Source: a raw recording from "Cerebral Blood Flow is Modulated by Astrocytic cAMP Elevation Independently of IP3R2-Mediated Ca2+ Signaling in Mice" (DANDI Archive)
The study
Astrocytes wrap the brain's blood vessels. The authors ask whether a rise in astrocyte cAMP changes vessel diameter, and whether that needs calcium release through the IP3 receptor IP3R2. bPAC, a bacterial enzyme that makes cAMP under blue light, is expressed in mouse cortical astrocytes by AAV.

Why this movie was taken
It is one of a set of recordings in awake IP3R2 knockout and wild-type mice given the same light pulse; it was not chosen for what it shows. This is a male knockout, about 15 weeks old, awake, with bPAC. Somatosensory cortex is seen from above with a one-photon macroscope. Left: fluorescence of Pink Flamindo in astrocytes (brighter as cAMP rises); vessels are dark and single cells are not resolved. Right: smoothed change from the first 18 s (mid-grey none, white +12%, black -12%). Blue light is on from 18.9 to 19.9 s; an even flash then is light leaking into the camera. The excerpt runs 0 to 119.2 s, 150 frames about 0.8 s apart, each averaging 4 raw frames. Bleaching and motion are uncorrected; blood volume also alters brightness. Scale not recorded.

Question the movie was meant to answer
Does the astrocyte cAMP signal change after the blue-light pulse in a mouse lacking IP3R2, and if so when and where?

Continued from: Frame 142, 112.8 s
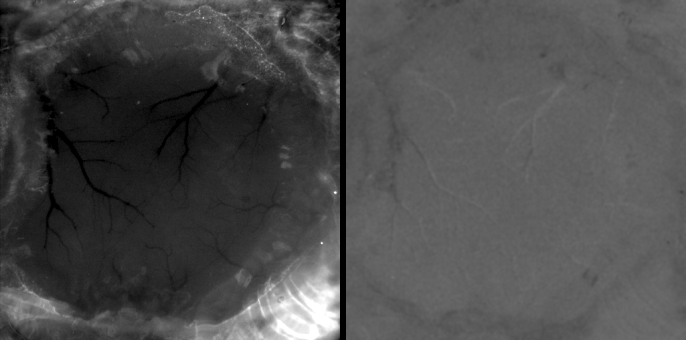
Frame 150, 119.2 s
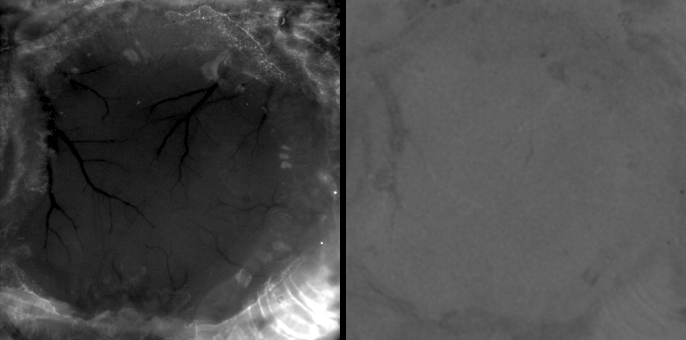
The astrocytes' cAMP probably stays near rest to the end, about 99 s after the pulse: Pink Flamindo wanders by only about 1%, with the upper and lower cortex still nearly matched.

The vessels make one more brief swing. The upper tree loses its brightening by 114.4 s, tree and lateral trunk are darkest around 114.4 to 115.2 s, and most of the upper tree's contrast then fades. With the brain position steady from then on, extra blood fits this darkening at least as well as movement. The distal piece of the descending branch stays dark throughout, so slightly more blood there, or the small displacement the brain has kept, is possible.

Overall, this knockout shows a Pink Flamindo rise after the pulse, strongest in the lower cortex, on a plateau from about 22 to 31 s and largely gone by 91 s. That fits bPAC-made cAMP, later cleared by phosphodiesterases, without requiring IP3R2, though a bPAC-free light control is needed. At least six probable movement bouts, with brief vessel swings and dips in cortical brightness, ride on this time course. Sustained vessel dilation or constriction is not demonstrated.

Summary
Astrocytes set their cAMP by balancing cyclase synthesis against phosphodiesterase breakdown, and bPAC adds a light-driven cyclase that needs neither a receptor nor IP3R2. Before the light, Pink Flamindo wandered by about 1 to 2% with no regional pattern, while vessel contrast already fluctuated. Light leakage hid the cells at 19.2 s. At 20.0 s the exposed cortex was roughly 6 to 11% above baseline, strongest in its lower half. Relative to the rim it gained a further 1 to 2% within about 2 s, then held a plateau of about 10 to 11% in the lower and 7 to 8% in the upper cortex until about 31 s, as continued bPAC synthesis, or a sensor near its limit, would produce. The decline was uneven. Corrected for the rim, the signal had halved by about 56 s in the upper cortex, 63 s in the lower cortex and 72 s in a lateral patch. By 91.2 s the upper and lower regions nearly matched, as expected if phosphodiesterases had cleared most of the extra cAMP. From 40 s the mouse probably stirred repeatedly, each time with brief vessel swings and a dip of about 1 to 2% in cortical brightness. No lasting change in vessel diameter was demonstrated.

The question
Partly answered. Pink Flamindo rises after the pulse in this knockout, so a cAMP rise without IP3R2 is very probable. The rise is present by 20.0 s, stays high from about 22 to 31 s, and is largely gone by 91.2 s. It covers most of the exposed cortex, strongest in the lower half, and lasts longest at the lateral side. The best evidence is the tens of seconds for which the cortex stays above the rim, and the regional contrast that fades by 91.2 s. A brief light effect on the sensor may add to the first frames, but in a related sensor it lasts only about 1 s [PMC11095934], and blue light alone raised Pink Flamindo little in cultured cells [PMC5544736]. The exact onset is hidden at 19.2 s, and the late level below baseline, shared with the rim, obscures full recovery. No bPAC-free recording was available. Two wild-type recordings of the set show the same plateau and decline, with rim-corrected plateaus of about 4 and 10%, against about 6 to 12% in four knockout recordings including this one. That is too few and too variable to show whether IP3R2 changes the response's size.

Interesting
1. The lateral patch outlasts the lower region that was strongest at 20.0 s: both stand out at 63.2 s, but mainly the patch does at 91.2 s, although its plateau was lower. Its astrocytes may have slower phosphodiesterase clearance or longer synthesis. Confidence is moderate: in a second recording of this mouse the band from the lower cortex to this patch also stays brightest late, which favours a local property, but fixed bright marks lie nearby. Mapping bPAC and sensor expression, and repeating with a phosphodiesterase inhibitor, would test this.

2. Starting near 40, 54, 74, 87, 94 and 108 s, one corner of the rim brightened, in most cases as the brain shifted slightly; large trees brightened, and the cortex dipped within about 3 s. In the first two and longest bouts, thin vessels, perhaps arteries, also darkened. Locomotion is known to lower haemoglobin in large draining veins before it rises in the cortex [PMC11931294], so arousal explains these swings better than cAMP. Confidence is moderate, since movement alone changes brightness. Diameter imaging with labelled plasma, plus pupil and movement tracking, would separate the causes.

3. Most of the rise was present in the first frame after the light, then grew slightly; wild-type recordings look alike. Fast cAMP synthesis during the pulse may mix with a brief sensor photoresponse. Confidence is moderate. Test with bPAC-free mice, a cAMP-insensitive sensor and faster sampling.

